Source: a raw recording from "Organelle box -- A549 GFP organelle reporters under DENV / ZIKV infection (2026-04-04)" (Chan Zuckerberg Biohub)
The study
Live A549 human lung adenocarcinoma cells, each well carrying one GFP-tagged organelle marker, were imaged in 3D every 6 h on a spinning-disk confocal under three conditions: uninfected, dengue virus or Zika virus. For this marker there is one well per condition, so differences between wells need not be due to virus. Fields of one well may overlap and are not independent replicates.

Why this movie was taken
It is one of 8 fields from the dengue well (A2), part of a systematic collection on organelles during infection; it was not chosen for what it shows and may be uneventful. Left: GFP-tagged LAMP1, a lysosome marker, as a maximum projection that may not span the cells' whole depth; gamma 0.7, fixed contrast, brightest parts can saturate. Right: label-free phase, one plane, reconstructed from brightfield. Five frames, at 0, 6, 12, 18 and 24 h after the first; filming began a few hours after virus was added (exact delay and dose not given). 0.352 µm per pixel. No channel reports which cells are infected. Cells can move, divide or detach unseen between frames. Bleaching, drift and focus are not corrected.

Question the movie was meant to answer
Do the LAMP1 signal, and the cells' shape, number and arrangement, change over 24 h in the dengue-exposed well, and if so how?

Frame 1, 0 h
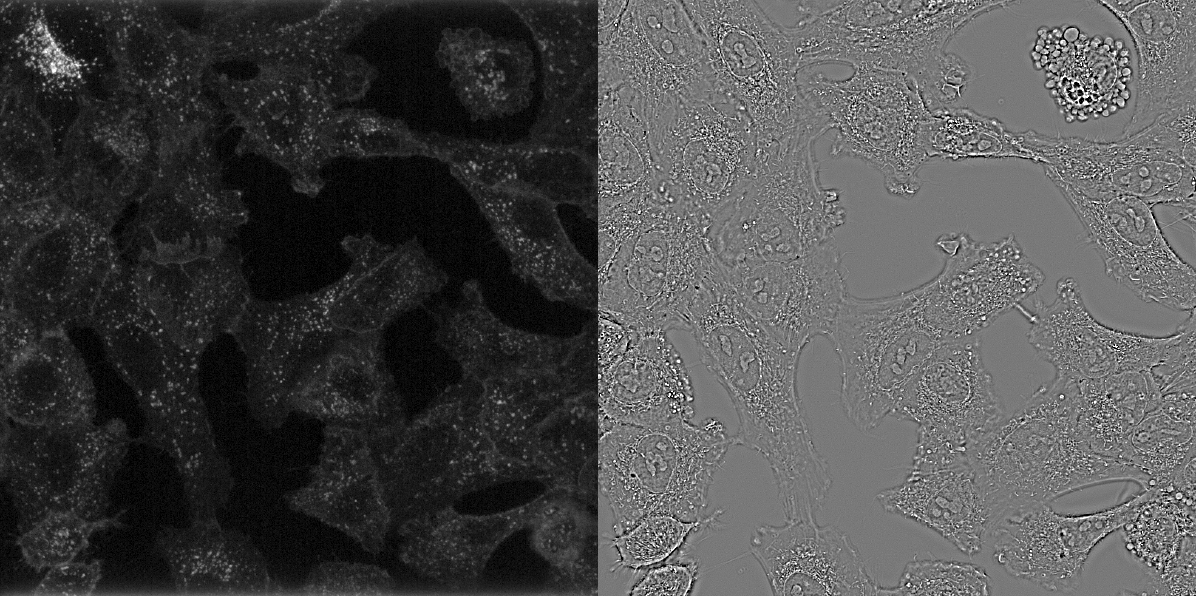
These are A549 lung epithelial-derived cells, spread on the substrate as a patchy sheet whose thin ruffled edges border cell-free gaps covering about a fifth of the field. LAMP1 is a heavily glycosylated membrane protein of late endosomes and lysosomes, the acidic compartments that digest endocytic and autophagic cargo. Motors carry these organelles along microtubules between the nucleus and periphery, and nutrients and stress shift that balance. In other work, dengue enters by endocytosis, fuses from acidified late endosomes (PMC2951369), replicates on ER membranes and alters autophagy (PMC3185800), so lysosome number, size or position could change with infection.

At this start, a few hours after virus addition, most cells look healthy: they are flat and adherent, with clear nuclei and nucleoli in phase. Their LAMP1 sits in many small, separate puncta spread through the cytoplasm, in some cells denser beside the nucleus. Fainter LAMP1 also traces cell edges and contacts, probably the small pool at the plasma membrane. One cell has a much brighter, crowded cluster, which could reflect higher tag expression or more lysosomes. An isolated cell in a gap is covered in round blebs, and a few cells at other free edges carry some too. Blebs form where actomyosin pressure lifts membrane off the cortex, in poorly spread living cells as well as dying ones (in stem cells, PMC6414319). This cell still adheres and holds LAMP1 puncta, and similar cells sit in an uninfected field of this experiment, so blebbing marks neither death nor dengue. Nothing here identifies infected cells.

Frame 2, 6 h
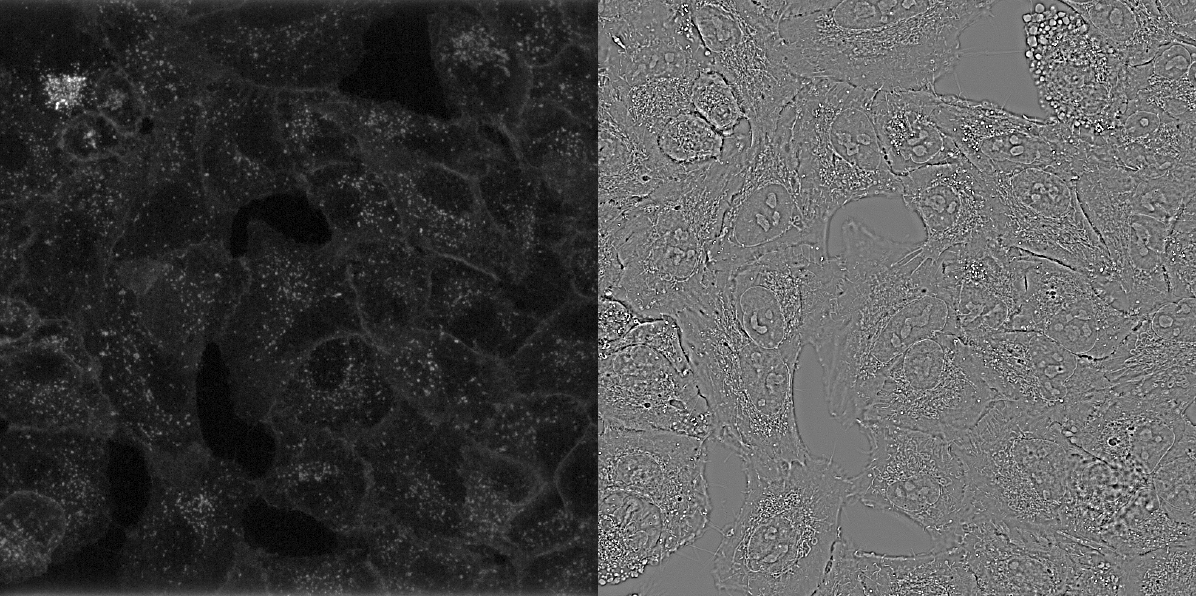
The sheet is closing its gaps: cells have spread and moved into the large central space, cutting the bare area from about a fifth of the field to about 6% and leaving a few small holes, one with a thin lamella extending into it. This is ordinary epithelial behaviour, probably driven by actin-based protrusion at free edges. Division may contribute, since two small, close-set cells with sharp phase borders could be recent daughters, though no mitosis was caught. LAMP1 now outlines more cell borders, as expected where membranes of neighbours meet or overlap.

The lysosomes themselves change little. LAMP1 remains in small, separate puncta, often grouped beside nuclei, with no widespread collapse or swelling; the brightest are slightly dimmer, which could be bleaching or focus. A very bright cluster near the earlier one has gone from an elongated patch of about 225 µm² to a compact one of about 135 µm². It lies over a patch of dense granules beside a clear nucleus in a cell that looks flat, so if this is the same cell its lysosomes probably gathered beside the nucleus rather than the cell rounding up.

What is probably the same blebbed cell still adheres. It now touches neighbours, keeps its LAMP1 puncta, and bears blebs mainly along the side facing the gap, so it is more likely respreading than dying rapidly. Another bleb-fringed cell borders a gap at the lower edge. Nothing here points specifically to dengue.

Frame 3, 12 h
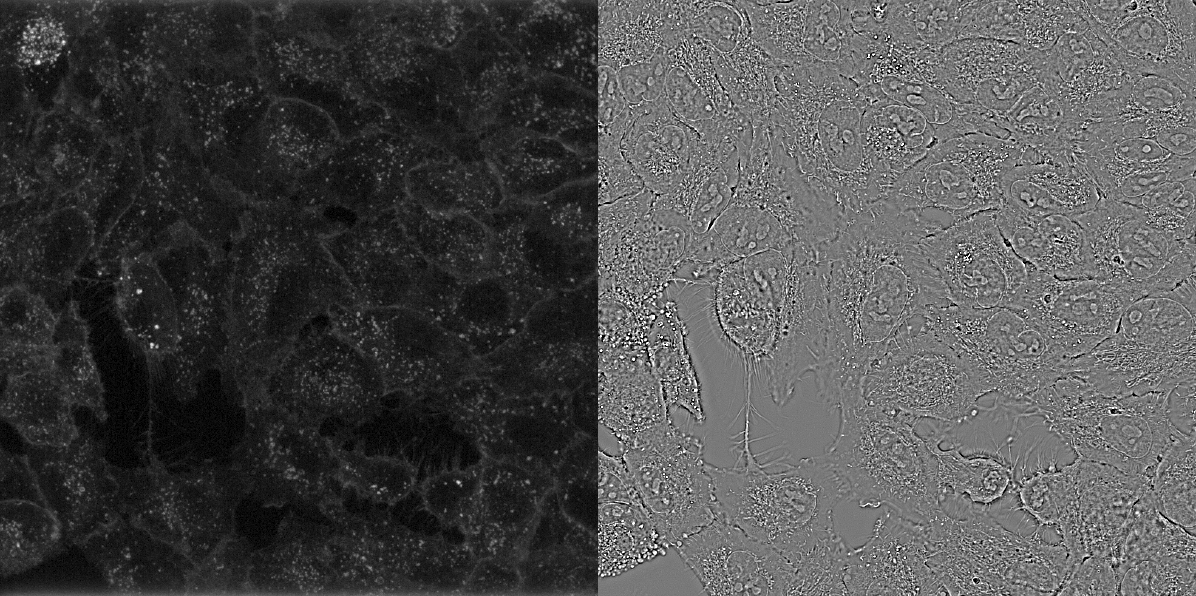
The sheet is remodelling, with gaps healing in some places and opening in others, so the total bare area stays near 5%. Neighbours have filled the upper gap and nearly closed the central one, while cells lower in the sheet have pulled back. One is now a compact oval, fringed with fine fibres and tethered to a neighbour by a long strand. These look like retraction fibres, membrane strands left at adhesion sites as actomyosin pulls the cell body in. Some carry faint LAMP1, fitting its small plasma-membrane pool. The oval cell's nucleus still shows nucleoli, so it is not in mitosis; migration or early stress could explain its retraction.

By another gap, two small cells joined at a narrow contact have compact, dense nuclei and the same fibre fringe. They could be daughters just out of mitosis, although shrinkage through injury is not excluded. They and the oval cell share a trait: a few large, bright LAMP1 spots, up to about 2 µm across, in place of many fine puncta. Their lysosomes have probably clustered or enlarged as the cells drew in, since compact, fibre-fringed cells in an uninfected field also carry such spots.

Most cells keep small, scattered or perinuclear puncta, so the lysosomes show no sheet-wide response. The exceptionally bright cluster remains, now rounder with more separate spots.

The first blebbed cell is no longer recognisable, and only spread cells occupy its area. It may have flattened, moved or detached. Without an infection marker, neither its loss nor the retraction can be assigned to dengue.

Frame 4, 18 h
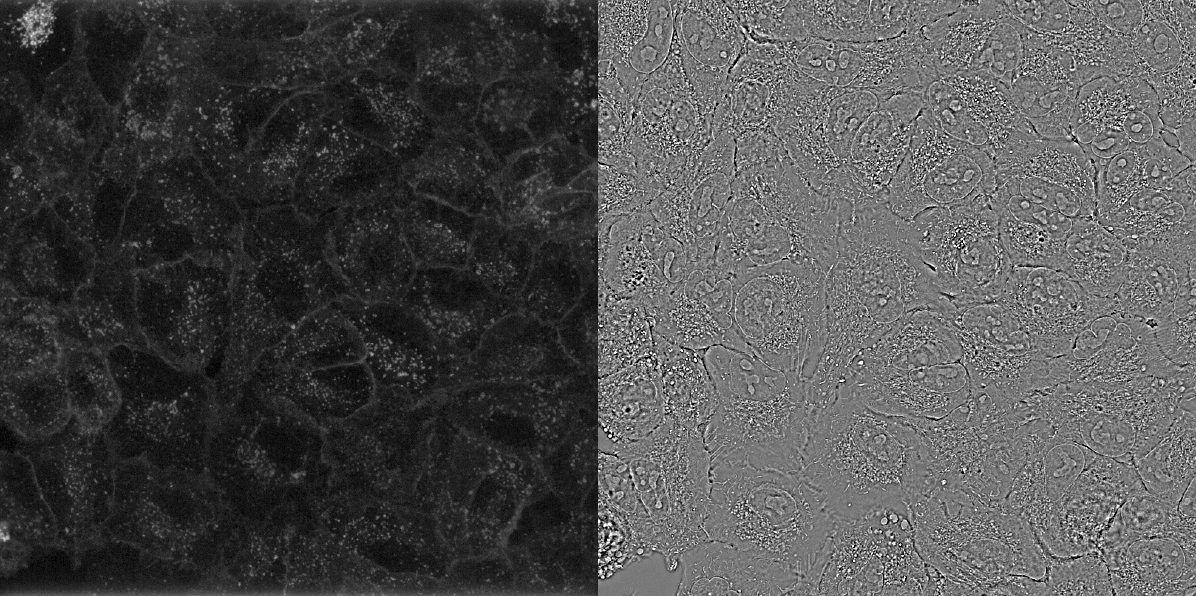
The sheet has reversed its retraction and become nearly confluent: cells now occupy almost all the lower gaps, leaving a narrow central slit and an opening at one corner. Neighbours probably spread on actin-rich lamellae until contact, with division adding cells. Two adjoining cells share a rounded outline, with a LAMP1-lined boundary between their nuclei, where one large cell seemed to lie earlier. They are probably daughters, although mitosis was not caught. LAMP1 marks many borders more clearly, probably because apposed or overlapping membranes add their signal.

The fibre-fringed oval cell, the small compact pair and their large bright LAMP1 spots are no longer recognisable. Spread cells with small puncta occupy both areas, so the contraction was probably a passing state more than lasting injury, if those cells stayed.

Most lysosomes remain small and separate, often beside nuclei. One cell near the lower edge has round, pale bodies in phase without obvious LAMP1 rings, which could be vacuoles or blebs like those on earlier free edges. At the corner opening, a bubbly, coarsely granular cell holds an unusually bright LAMP1 patch; its lysosomes may be packed together as it contracts, and it could be injured. The sheet is growing, with no widespread death or lysosomal response; infection remains unresolved.

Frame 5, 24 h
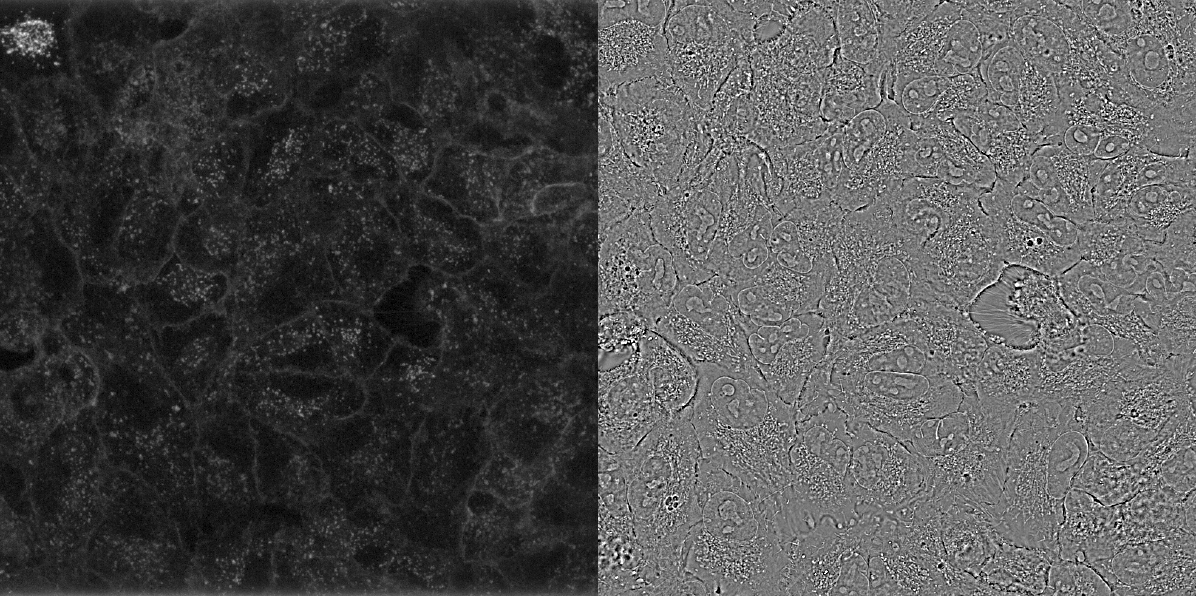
The sheet is nearly confluent but still under tension. Cells have closed the central slit and the corner opening, while a new hole has opened right of centre. Beside it, a cell has drawn into a dense, coarsely granular crescent. Fine parallel strands cross the bare area, probably retraction fibres left as actomyosin contraction overcame its adhesions. It keeps LAMP1 puncta and shows no clear fragmentation, so migration, pre-mitotic rounding or early injury all remain possible. An uninfected field at the same time also holds a contracted, fibre-fringed cell beside a small hole, so such retraction does not require virus. Another small gap lies at the left edge.

The probable daughters remain side by side, with elongated, parallel nuclei and LAMP1 still lining their boundary, as expected of sister cells held together in a crowded sheet. The bubbly cell at the lower corner now appears as a dark, vacuolated patch with little LAMP1, perhaps a dying cell, though it lies partly outside the field.

Lysosomes elsewhere remain small puncta, scattered or grouped beside nuclei, and the exceptionally bright cell persists. Several cells contain dark granules in phase, as some did earlier, perhaps lipid droplets or vesicles, without matching LAMP1 enlargement.

Over 24 h, the cells crowded and rearranged, but their lysosomes showed no obvious sheet-wide change: puncta stayed near 8 per 100 µm² of cell area and kept their size. Without an infection marker, this neither shows nor excludes a dengue effect.

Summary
A549 cells spread, pull back and divide to fill free space, while their lysosomes, marked by LAMP1, digest endocytic and autophagic cargo. At 0 h the cells formed a patchy sheet with gaps over about a fifth of the field. By 6 h they had spread or migrated into most of the central space, leaving about 6% bare. At 12 h upper gaps were filled, but lower cells had retracted, leaving fine fibres that probably marked old adhesions. By 18 h the sheet had nearly closed again, and at 24 h a crowded sheet surrounded one new hole beside a contracted cell. Probable daughters at 18 and 24 h suggest division contributed, although no mitosis was caught and cells may also have moved in.

Throughout, most lysosomes stayed small and separate, scattered or grouped beside nuclei. The exceptions were local: a few contracted cells at 12 h held large, bright LAMP1 spots. LAMP1 outlined more cell borders as contacts increased. One cell or lineage near a corner of the field was probably the source of the exceptionally bright cluster in every frame.

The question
The movie answers partly. Cells became more numerous, from roughly 30 visible nuclei to nearly 60, and their arrangement changed clearly: compare 0 h with 18 and 24 h, with temporary retraction at 12 h. Shapes shifted from spread, free-edged cells to packed ones. LAMP1 puncta showed no obvious sheet-wide swelling, collapse or loss: they stayed near 8 per 100 µm² of cell area, with unchanged size. The brightest puncta dimmed by about a fifth, while border signal became more extensive. Two uninfected fields also closed their gaps and gained border signal, and one showed similar dimming, so ordinary growth, migration and imaging could explain what changed. Smaller differences cannot be judged, because bleaching, focus and projection depth may differ and each condition has one well. Without an infection marker, this field neither shows nor excludes a dengue effect.

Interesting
1. LAMP1 marks cell borders and, at 12 h, some retraction fibres. This could be a plasma-membrane pool supplied by lysosome exocytosis or tag overexpression. Uninfected cells show the border signal too, so it needs no virus. The signal is clear, the cause uncertain; staining unpermeabilised cells for surface LAMP1, alongside untagged controls, would help.

2. Contracted cells gather LAMP1 into a few large spots. At 12 h the oval cell and a small adjoining pair share this, and compact cells in an uninfected field look similar. The blebbed cell at 0 h is another passing state: it probably still adheres at 6 h with LAMP1 puncta and fewer blebs, and in an uninfected field a similar cell position held a spread, unblebbed cell by 18 h. Respreading is therefore likelier than death, though its fate here was not followed. Imaging every few minutes with a caspase reporter would separate these and show whether the lysosomes fuse or only cluster.

3. Several cells hold dark phase granules at 24 h, without matching LAMP1 enlargement. They could be lipid droplets or other vesicles. Similar granules appear earlier and in uninfected fields, and dengue is reported to deplete lipid droplets through autophagy in hepatocyte lines (PMC3185800), so they are poor evidence of infection. Lipid dye plus dengue NS3 or double-stranded RNA staining, in infected and uninfected wells, would test this.

